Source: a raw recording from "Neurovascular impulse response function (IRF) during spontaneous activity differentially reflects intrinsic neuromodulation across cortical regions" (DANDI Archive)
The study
The authors use widefield imaging of dorsal cortex in awake, head-fixed mice to relate spontaneous neuronal calcium to haemoglobin changes and to release of norepinephrine or acetylcholine, while pupil, whisking and body movement track arousal.

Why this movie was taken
It is one of many recordings, from a set made before and after noradrenergic receptor blockade; this one is 80 to 90 min after injection (blockers not named). No stimulus is given. The mouse is a female Thy1-jRGECO1a with a cannula and a window over one hemisphere, anterior up. Left: jRGECO1a, population neuronal calcium. Right: total haemoglobin (blood volume) from reflectance. Brighter is more, darker less, relative to each pixel's clip median, so steady levels are invisible. No norepinephrine panel is shown. The 54 s excerpt has 181 frames, 0.3 s apart; every second haemoglobin frame is interpolated. Black to white: calcium -8.3 to +16.3% dF/F, haemoglobin -3.3 to +4.2 uM. Single cells are not resolved; vessel artefacts can remain in calcium; motion and bleaching were not corrected by the clip makers. Spatial scale not recorded; the picture may be rotated or mirrored. Pupil is 3 to 7% of eye diameter, highest at 34 to 36 s; whisking is slightly raised at 0 to 2 s, and whisking and movement at 50 to 52 s.

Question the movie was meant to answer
With noradrenergic receptors blocked, how do spontaneous calcium and blood volume vary across cortex, and how are they related in time and place?

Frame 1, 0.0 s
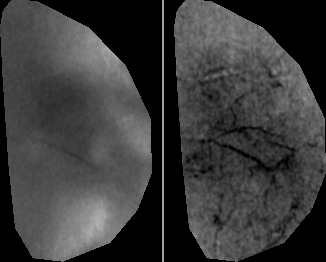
The dorsal cortex of one hemisphere is filmed here in an awake mouse. Excitatory neurons, mostly pyramidal cells, carry jRGECO1a, whose pooled signal follows calcium entry during spiking and synaptic activity in cell bodies and neuropil. Surface arteries branch over the tissue and feed penetrating arterioles. Normally, local activity relaxes arteriolar smooth muscle, so blood volume rises about a second after neuronal activity (PMC7758068). Norepinephrine from the locus coeruleus can work against this by constricting vessels (PMC12516802), and it also alters neuronal excitability; with its receptors blocked, the movie asks how closely blood volume still follows calcium.

At this moment activity is regional. Neurons in posterior cortex, probably visual areas, and along the anterolateral margin are about 5 to 6% above their median calcium, with weaker activity in a lateral patch, while central cortex, probably sensorimotor, is slightly below. Whisking is slightly raised, but one frame cannot link it to this pattern. Haemoglobin does not mirror the calcium map: central and posterior tissue lies 1 to 2 uM below its median, anterior tissue is near it, and a branching vessel tree is lower still, which suggests pial arteries narrower than usual. The paired light and dark edges on an anterior vessel could instead reflect slight brain motion. Any vascular response to the current activity may still be to come.

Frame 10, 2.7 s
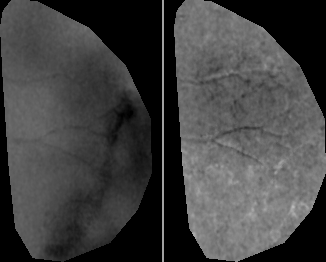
Groups of excitatory neurons activate in brief, shifting bursts and then fall quiet together. At 0.3 to 0.6 s a compact lateral patch, possibly barrel cortex given the slightly raised whisking, flares for two frames. By 1.2 s calcium peaks along the lateral margin, in posterior cortex and at the anteromedial pole. It fades by 1.8 s, and by 2.7 s the lateral and posterior strip is well below its median while medial cortex stays nearer baseline. The dip largely overlaps the earlier peak, so a shared pause in firing after the burst is likely. Its fine branching edges outline vessels, but blood volume there is still low when they first darken at 2.1 to 2.4 s, so extra haemoglobin absorption does not explain the onset.

Blood volume rises more slowly and diffusely: posterior and lateral tissue is slightly raised by 2.7 s, about 1.5 s after the calcium peak, while central-anterior cortex lags. This fits a delayed dilation, but one episode cannot prove coupling. The pial tree gains paired edges at 1.8 s and nearly vanishes by 2.4 s, so brain motion may explain part of the narrowing I suggested earlier.

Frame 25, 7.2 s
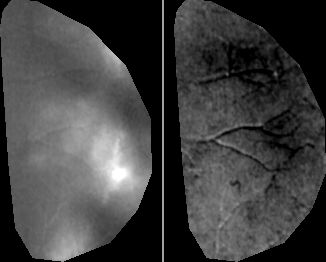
Posterior blood volume now completes the delayed rise: by 3.6 s the tissue and branching vessels are clearly above median, about 2.4 s after the calcium burst, and they stay raised to 4.8 s before declining. This supports dilation following activity, although the filling also covers posteromedial tissue, where calcium had risen only about 2%. Meanwhile posterior neurons stay quiet, at their lowest and widest at 5.1 s, and recover within 0.6 s, by 5.7 s. Those vessels remain raised as the dip clears, so it was mainly neuronal.

Excitatory populations then re-engage region by region: the lateral margin flares from 4.8 s to a peak beyond the display maximum at 6.0 s, the anterolateral margin peaks at 6.3 s with the posterior pole following, and a compact posterolateral focus fires with central cortex at 7.2 s. This could be a travelling wave or successive local bursts. Blood volume instead falls, anteriorly and laterally first, then broadly, probably a lagged return after the quiet spell. The lateral margin's blood volume is lowest at 6.0 s and has recovered only slightly 1.2 s after its peak, so a response may still be developing. Paired vessel edges at 7.2 s again suggest motion, but the diffuse fall began before them.

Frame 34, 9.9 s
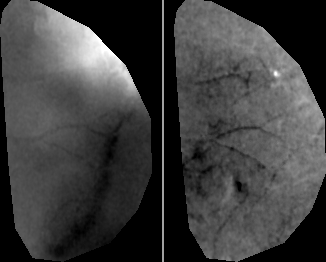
Excitatory populations switch between brief pauses and regional bursts within a few hundred milliseconds. The 7.2 s burst collapses by 7.8 s, with anterior-central and lateral neurons well below median and only weak activity left posteriorly. Central and lateral neurons recover by 8.1 to 8.4 s, then the lateral margin and a posterior patch peak at 8.7 to 9.0 s. Most cortex, including anterolateral cortex, dips at 9.3 s before anterolateral neurons flare at 9.6 to 9.9 s, while the posterior patch gives way to a quiet strip reaching the posterior pole. That intervening lull favours successive regional bursts over one continuous forward wave. Posterior haemoglobin stays below median under the strip, so its posterior part is probably a neuronal pause.

Blood volume now recovers region by region, each about 2 to 2.5 s after its own burst: the anterolateral and lateral margins rise from deep lows to near median by 8.4 s, after their bursts at 6.3 and 6.0 s, and the posterolateral tissue that fired at 7.2 s refills from 9.0 to 9.6 s. These matched delays suggest local dilation. A posteromedial patch falls instead, and within it a short hooked vessel turns sharply dark, lowest near 9.0 s. A compact anterolateral spot brightens well above its surroundings. Both could be single small vessels changing calibre or red-cell content.

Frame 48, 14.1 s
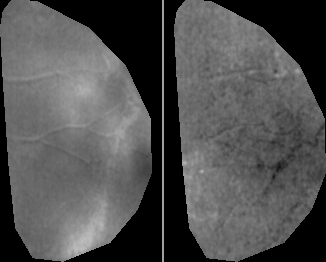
Excitatory populations repeat a sequence: after collapsing by 10.5 s and falling broadly quiet at 11.4 s, central and lateral neurons reignite at 12.0 s, two compact lateral foci follow at 12.6 s, and strong anterolateral activity builds from 12.9 s to a peak at 13.2 to 13.5 s. Lateral activity also preceded the anterolateral peaks at 6.3 and 9.9 s, though with a lull before the latter. Such brief, synchronised bursts suit a low-arousal cortex, given the small pupil; a travelling wave and relayed local bursts both remain possible. Posterior neurons stay suppressed until 12.3 s, then recover to 5% above median at 13.2 s, together with the anterolateral peak, so these regions can fire at once.

Anterior blood volume rises to 11.4 s, plausibly a delayed response to the 9.6 to 9.9 s activity. Lateral vessels then fall by 13.8 s, about 2.5 s after the broad pause, despite the modest 12.0 to 12.3 s burst. Calcium brightens along branches where it was dark earlier, although lateral blood volume has hardly changed sign, so this fine vessel-shaped detail follows the calcium around it rather than haemoglobin absorption. The hooked vessel fades back to median by 13.2 s.

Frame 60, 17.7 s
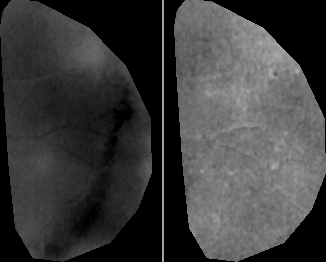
Excitatory populations now produce the strongest burst so far, then hand activity forward. Posterior neurons, already rising at 14.1 s, are joined at 14.7 s by central cortex and an intense lateral focus while anterolateral neurons stay quiet. By 15.9 s this reverses: anterolateral neurons peak as lateral and posterior ones fall silent. This order again fits a travelling wave. However, anterolateral cortex reignites at 17.1 to 17.4 s after only moderate activity at the lateral edge, so it can probably also burst locally. By 17.7 s most of the cortex is quiet, most deeply along the lateral-to-posterior strip that had fired hardest, suggesting a shared pause after strong firing.

Blood volume follows more slowly. Lateral vessels stay low until about 15.6 s, then rise to or slightly above their median by 16.2 to 16.8 s, about 1.5 to 2 s after the burst, plausibly delayed dilation. Sharp vessel lines at 16.2 to 16.5 s suggest that motion sharpened this jump, but the tissue stays raised after they fade. The strip darkened by 15.6 s, before this recovery, so rising blood volume cannot explain its onset.

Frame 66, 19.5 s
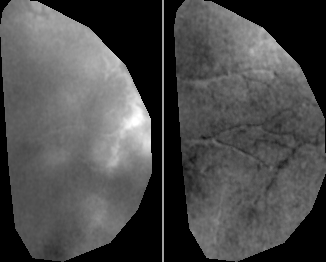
Excitatory populations burst twice around a brief shared pause, and the first burst runs the other way from earlier sequences. Anterolateral neurons ignite at 18.0 s, activity strengthens backward along the lateral margin by 18.3 to 18.6 s, and a posterior patch grows from 18.6 s to its peak at 19.2 s, when most other cortex is quiet. At 19.5 s lateral and anterolateral neurons fire together as that patch fades. A travelling wave can therefore run either way, or regions take turns independently; a fixed lateral-to-anterior route looks unlikely.

The lateral part of the dark strip vanishes within 0.3 s at 18.0 s while haemoglobin barely changes, so that dip was mainly neuronal.

Blood volume falls from about 18.6 s in central and lateral tissue and along branching vessels, plausibly a lagged response to the lateral pause that had lasted from 15.9 to 17.7 s. Anterolateral tissue instead stays about 1 uM raised, perhaps reflecting its repeated bursts since 15.9 s, so vascular responses differ by region. Paired vessel edges suggest some motion, but the diffuse fall extends beyond them.

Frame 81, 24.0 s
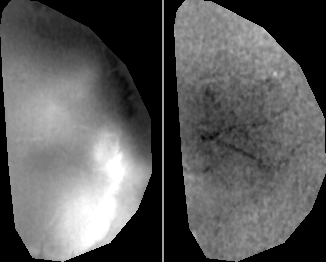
Excitatory populations finish one burst and start a stronger one, with posterior and anterolateral cortex sometimes in opposition and sometimes overlapping. After near-quiet at 20.4 s, neurons in the posterior part of the lateral-to-posterior strip fire at 21.0 to 21.3 s while the anterolateral margin is low; the lateral margin follows at 21.6 s and anterolateral cortex peaks at 21.9 s, with posterior activity still fading. Most cortex is quiet by 22.5 s. A posterolateral focus grows from 23.4 s into an intense posterior and lateral burst at 24.0 s, with central cortex recruited and anterolateral neurons deeply suppressed. Posterior-first order returns, so both directions occur.

Blood volume now divides by region. Posterior and lateral tissue is low at 20.4 to 21.6 s and returns to near median by 23.4 to 24.0 s, about 2.4 s after the 21.0 s burst, plausibly delayed dilation. Central tissue and its branching vessels stay low, matching the weak central activity at 20.4 to 22.5 s. Reduced haemoglobin would brighten calcium, so that central dip is probably neuronal. Anterior volume is highest at 21.0 to 21.6 s, 2 to 3 s after the anterolateral bursts, then eases. The 24.0 s burst has no clear vascular response yet.

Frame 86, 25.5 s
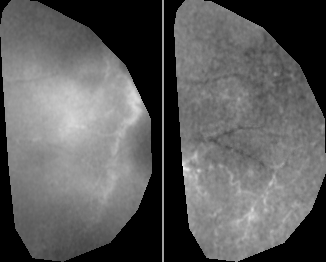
Excitatory populations burst twice more, with posterior and lateral neurons turning on and off around a central patch that stays active. Posterior firing drops by more than half by 24.3 s, leaving a compact lateral focus that fades by 24.6 s, while medial-central neurons keep firing. A posterior focus re-ignites at 24.9 s, then fades as lateral and central neurons fire strongly at 25.2 s. At 25.5 s central activity persists and the far anterolateral margin is still active. Because central cortex is active throughout, this is only partly a forward sequence, and relayed local bursts fit as well as a travelling wave. The narrow lateral line follows vessel-like branches at 25.2 s, so its sharpest brightness is probably an optical effect over vessels; the broader glow is safer evidence of firing.

Posterior tissue is already slightly above median at 24.0 to 24.6 s, too early for the 24.0 s burst and perhaps a late response to firing at 21 s. Posterior and posteromedial vessels then stand out by 25.5 s, about 1.5 s after the 24.0 s burst, plausibly by arteriolar dilation. Anterolateral volume falls after that region's suppression. Central tissue partly recovers following its renewed activity, though its branching vessels remain low. These regional differences support local, delayed coupling persisting under the blockade, without showing whether the blockade altered it.

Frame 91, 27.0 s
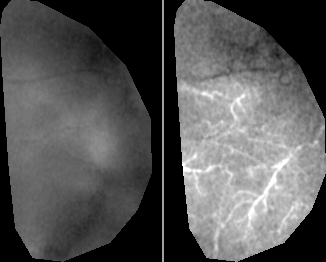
Blood volume now rises strongly across posterior and central cortex, the clearest sign yet of arterial dilation following neuronal activity. Posterior vessels keep filling after the closely spaced bursts, whose responses probably add together. Central branches turn from below to above median between 25.5 and 25.8 s and keep filling to 27.0 s, about 2 s after central firing began at 24.0 s. Whole branches brighten with the surrounding tissue, so motion is an unlikely cause. Anterolateral tissue falls to about 1.6 uM below median, matching its suppression since 22.5 s; this regional contrast argues against a purely global vascular swing.

Excitatory populations meanwhile fire in changing combinations. At 25.8 s central neurons fall quiet as a posterior focus ignites. Central activity returns at 26.1 s, and by 26.4 s the lateral margin also peaks. A compact lateral focus, possibly barrel cortex, peaks at 26.7 s as posterior firing collapses. Posterior and central activity overlap, so relayed or independent bursts fit better here than one simple wave. By 27.0 s most neurons are quiet; the posterior collapse is too abrupt for the slower blood filling, so it is mainly neuronal.

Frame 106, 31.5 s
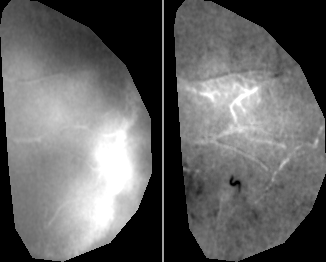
Posterior cortex pauses for about 3 s and then joins one of the strongest bursts yet, matching that at 14.7 s in its peak, while blood volume still reflects the earlier pattern. Posterior neurons are deeply quiet from 27.6 to 29.4 s, and the dip remains as haemoglobin falls toward median, so it is probably mainly neuronal. Central-anterior neurons fire at 28.5 to 28.8 s, pause at 29.1 s, and fire again from 29.4 s, their activity shifting backward and toward the midline by 30.0 s. After a lull at 30.6 s with weak lateral and posterior-pole foci, a lateral and a posterior focus appear at 30.9 s and fire together at 31.5 s, beyond the display maximum, while anterolateral neurons stay suppressed.

Posterior blood volume peaks near 27.6 s and drains below median posteromedially by 31.5 s, whereas central-anterior branches stay filled, matching their renewed activity. This supports local coupling. The short hooked vessel that darkened at 7 to 12 s darkens again from 28.2 s to about 2 uM below median, while its surroundings drain only to median. Its return at the same place argues against motion jitter and suggests a small vessel that constricts or empties of red cells as its region drains. No vascular response to the new burst is visible yet.

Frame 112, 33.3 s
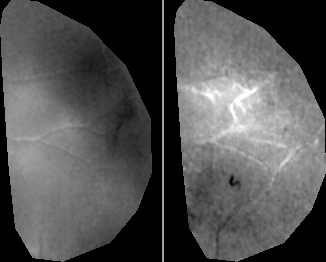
Excitatory populations pass the strong burst to new regions, then re-engage almost everywhere and fall quiet. Lateral and posterior firing roughly halves by 31.8 s and weakens further at 32.1 s, as the previously suppressed anterolateral margin recovers. The lateral margin flares at 32.4 s with broad central recruitment, and by 32.7 s a medial-central patch, probably sensorimotor, peaks beyond the display maximum. Posterior and lateral neurons fire again at the same time, at 9 to 11% from 32.4 to 33.0 s, so this is the broadest burst so far. The central patch grows largely in place, so relayed or parallel bursts fit better than one wavefront. By 33.3 s anterolateral and lateral neurons are below median. The branching lateral pattern flips from bright to dark without a matching haemoglobin swing; its fine detail follows the calcium around it and is not separate evidence of firing.

Central-anterior blood volume stays high, and lateral-central tissue fills slightly by 33.3 s. Posterior tissue remains low 1.8 s after its intense burst, so the earlier 1.5 s delay is not fixed; a slower response may follow. A posterior vessel darkens from 33.0 s, but paired edges elsewhere make motion possible.

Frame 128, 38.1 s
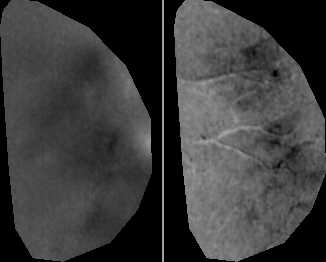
Blood volume peaks and then drains while excitatory activity becomes weaker and more local. Central-anterior tissue reaches its fullest at 34.2 s, 1.5 s after the medial-central burst, and stays high to 36.0 s. Posterior tissue crosses its median at about 33.9 s, roughly 2.4 s after its 31.5 s burst, while posteromedial tissue refills more slowly, to 36.0 s.

Most neurons are quiet at 34.2 s, most deeply along the lateral-to-posterior strip, and posterior neurons stay far below median until after 36 s, probably a neuronal pause. The lateral margin fires at 35.1 to 35.4 s, anterolateral neurons peak at 35.7 s, a lateral patch follows at 36.0 to 36.3 s, and at 37.2 s a lateral focus is bright as posterior neurons recover to median. By 38.1 s only a far-lateral focus is bright.

Lateral volume falls from 34.8 s and central volume from 36.0 s, plausibly after the pause. Anterolateral tissue also drops below median by 38.1 s, so its burst brought no visible filling within 2.4 s. The pupil peak at 34 to 36 s leaves an arousal contribution possible.

The hooked vessel's dark signal clears by 34.2 s, as its region refills. A compact anterolateral spot turns dark from 35.4 s, where the bright spot lay at 8 to 12 s, so one small vessel probably changes calibre or red-cell content in both directions.

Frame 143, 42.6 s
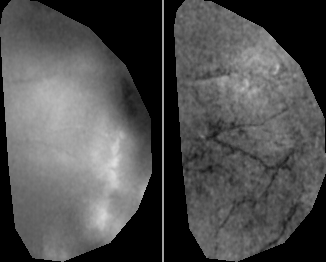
Cortical blood volume drains to a broad trough, then refills first anterolaterally, while excitatory firing builds from a weak, local state into a wide burst. Lateral-to-posterior neurons are quiet at 39.0 s, and posterior ones stay low through 40.2 s. Anterolateral neurons flare at 39.6 to 39.9 s and are active again, with the lateral margin and briefly the posterior cortex, at 41.1 s; posterior neurons dip once more at 41.7 s. A lateral focus follows at 42.0 s, and by 42.6 s central, lateral and posterior populations fire together while the far anterolateral margin falls silent, renewing their opposition. Lateral haemoglobin was lower at 41.4 s, when calcium was dim, so reduced absorption cannot explain this burst.

Pial branches and surrounding tissue reach their low at 39.6 to 41.4 s, plausibly arterial narrowing after weak activity; paired edges suggest some motion, but the loss persists. Anterolateral tissue is lowest at 39.6 s and rises above median by 42.0 s, about 2.4 s after its flare, consistent with local delayed dilation. The compact anterolateral dark spot clears with this refilling, which favours relaxation of a constricted small vessel over red-cell stalling. Central and posterior vessels remain low, with no response to the new burst yet.

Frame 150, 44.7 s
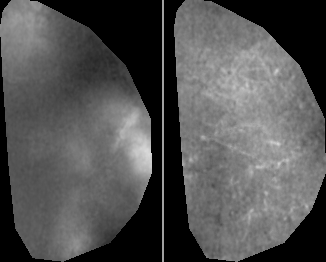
Excitatory populations hand the wide burst outward to the cortical margins, then reignite laterally. Central activity fades by 43.2 s as the previously silent anterolateral margin flares and the quiet zone shifts back to the lateral margin. Posterior neurons stay active through 43.8 s alongside anterolateral ones, so the opposition I described is common but not obligatory. Lateral neurons then fire from 44.1 s, beyond the display maximum at 44.4 s, while anterolateral neurons fall quiet and an anteromedial patch joins. This resembles a backward wave along the margin, but the abrupt lateral onset equally fits a local burst. Lateral haemoglobin was already low at 43.8 s, when calcium was dark, so reduced absorption cannot explain the flare.

Central and posterior vessels go from below median at 43.2 s to near it at 43.8 s, with some branches slightly above by 44.7 s, plausibly dilation following the 42.6 s burst. Paired edges at 42.9 to 43.2 s suggest that motion sharpened this abrupt change. Central-anterior tissue remains filled; the new lateral burst has no vascular response yet.

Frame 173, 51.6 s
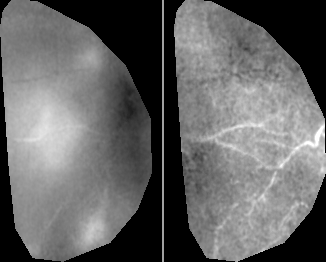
The lateral artery-like tree now dilates strongly, and the cortex then becomes broadly active as the mouse moves. Lateral neurons fire a second strong burst at 45.3 to 45.9 s, about 15% above median, on the heels of the 44.4 s one. The posterolateral trunk is filling by 45.0 s and its far-lateral segment follows by 45.6 s; both are very full by 47.4 s, about 2 to 3 s after these bursts. The far-lateral segment stays full through 51.6 s. Dilation can spread upstream along artery endothelium (PMC12337775), which may explain this order, although this segment also lies over the firing cortex. Posterior tissue fills too and stays about 2 uM raised through 50.4 s. Anterolateral volume instead falls to more than 2 uM below median from 49.2 s, after neurons there stay suppressed, so responses remain regional.

Activity alternates between a posterior patch, strongest at 47.4 s, and a lateral burst at 48.9 to 49.2 s. At 50.1 to 50.4 s most regions fire together, then a medial-central patch, probably sensorimotor, dominates from 51.3 s as the lateral margin falls silent. Whisking and movement at 50 to 52 s make a behavioural contribution likely. The abrupt field-wide haemoglobin dip at 51.0 s lasts one sample and is probably motion. Anterolateral volume recovers to near median by 51.6 s. Calcium lines match filled vessels, so they are probably artefact.

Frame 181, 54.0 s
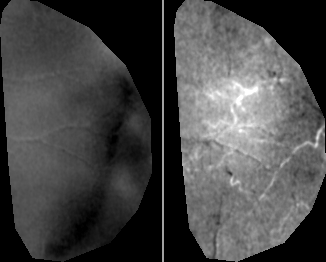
Central cortex now receives a strong vascular response as excitatory activity subsides. The medial-central burst fades steadily from 51.6 s, and the posterior patch is gone by 53.1 s. Anterolateral neurons fire weakly and intermittently at 52.8 to 53.1 s and 53.7 s. By 54.0 s only small lateral foci stand out, and the lateral-to-posterior strip is deeply quiet; haemoglobin is not broadly raised there, so this is probably mainly a neuronal pause.

Blood volume rises across the field at 52.2 s, just after the movement, then recedes except in the centre. A central-anterior vessel and its surrounding tissue stay filled from 51.6 to 54.0 s, near the fading burst, plausibly through local dilation with an arousal contribution. Meanwhile the lateral tree drains: its trunk eases to about 1 uM, a medial branch turns dark and a posterior vessel falls below median. The hooked vessel that was dark at 28 to 34 s is now filled, beside a darkening segment, suggesting redistribution of red cells, although motion could contribute.

Across the clip, blood volume follows local calcium best at a delay of about 2.7 s, with a moderate average correlation near 0.5, so much of its variation is left unexplained. This clip alone holds no pre-blockade period, so noradrenaline's role remains open here.

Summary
Excitatory neurons across dorsal cortex fire in regional bursts separated by shared pauses, and blood volume follows slowly through what is probably arteriolar dilation and recoil. Calcium patterns change within 0.3 to 0.6 s. Posterior and lateral populations sometimes alternate with anterolateral ones (14.7 to 15.9 s, 24.0 s, 31.5 s) and sometimes overlap (13.2 s, 43.8 s). Some sequences run forward (14.7 to 15.9 s) and some backward (18.0 to 19.2 s), with no consistent direction over the clip.

Posterior vessels fill at 25.5 to 27.6 s after bursts at 24.0 to 26.4 s. The broadest burst, at 32.7 s, engages central, lateral and posterior cortex, and central-anterior blood volume peaks at 34.2 s. Firing then becomes weaker and more local, and vessels drain to a broad trough at 39.6 to 41.4 s. Lateral bursts at 44.4 and 45.6 s precede the fullest lateral trunk at 47.4 s. Broad then central activity during movement, at 50.1 to 51.6 s, precedes central filling that lasts to 54.0 s, when the lateral-to-posterior strip is deeply quiet, probably a pause in firing.

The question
Calcium varies as fast, regional bursts; blood volume varies more slowly, with regional patches and branching vessels. Across the cortex, blood volume follows local calcium best at about 2.7 s (mean correlation 0.48; at most 0.14 when the two are shifted apart in time), and the relation survives removal of the field-wide average (0.42), so coupling is partly local. Single episodes show it laterally (6.0 then 8.4 s; 44.4 to 45.6 then 47.4 s), posterolaterally (7.2 then 9.6 s), centrally (32.7 then 34.2 s) and posteriorly (31.5 then 33.9 s). It is still loose: the 35.7 s anterolateral burst brings no filling within 2.4 s, and closely spaced bursts make pairings uncertain.

Comparison with other recordings suggests slower coupling after blockade. Before injection, this mouse and another show a best delay of about 0.9 s; after injection, this mouse 10 min earlier shows 2.4 s and the other mouse 3.3 to 3.9 s. Waking rest typically gives about 1.2 s, and NREM sleep changes it by only a few hundred milliseconds (PMC7758068). However, these are single 54 s excerpts, the mice moved more and had larger pupils beforehand, and no vehicle injection was available. A blockade effect is therefore plausible but not shown, because low arousal and stillness changed with it.

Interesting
1. Calcium and blood volume both fluctuate about 1.5 to 2 times more here than before injection in this mouse, with smaller pupils and almost no movement. Loss of noradrenergic tone, drowsiness, or both could release synchronised bursts and slow vascular swings. The difference between excerpts is fairly secure; its cause is a guess. Recording electroencephalogram and muscle tone after vehicle or blockers, and comparing matched arousal states, would separate these.

2. The far-lateral trunk fills slightly after the posterolateral trunk at 45 to 47 s, stays full through 52.2 s, and has eased to about 1 uM by 54.0 s. This could mean dilation conducted upstream through endothelium (PMC12337775), slow recoil of a large artery, or repeated lateral firing beneath it. Confidence is moderate for the persistence and low for the cause. Two-photon diameter measurements along the vessel, with endothelial conduction disrupted, would test it.

3. Two small vessels change far more than their surroundings, repeatedly. A hooked one darkens at 7 to 12, 21.6 to 23.4 and 28 to 34 s, when its region drains, and is filled at 53 s. An anterolateral spot is bright at 8 to 12 s and dark at 35.4 to 41.4 s. Active constriction and dilation, or changing red-cell content, could explain this. Confidence is moderate that the changes are vascular, because they recur in place and follow regional volume, and low for the mechanism. Motion-corrected two-photon imaging of labelled plasma and red cells would distinguish them.

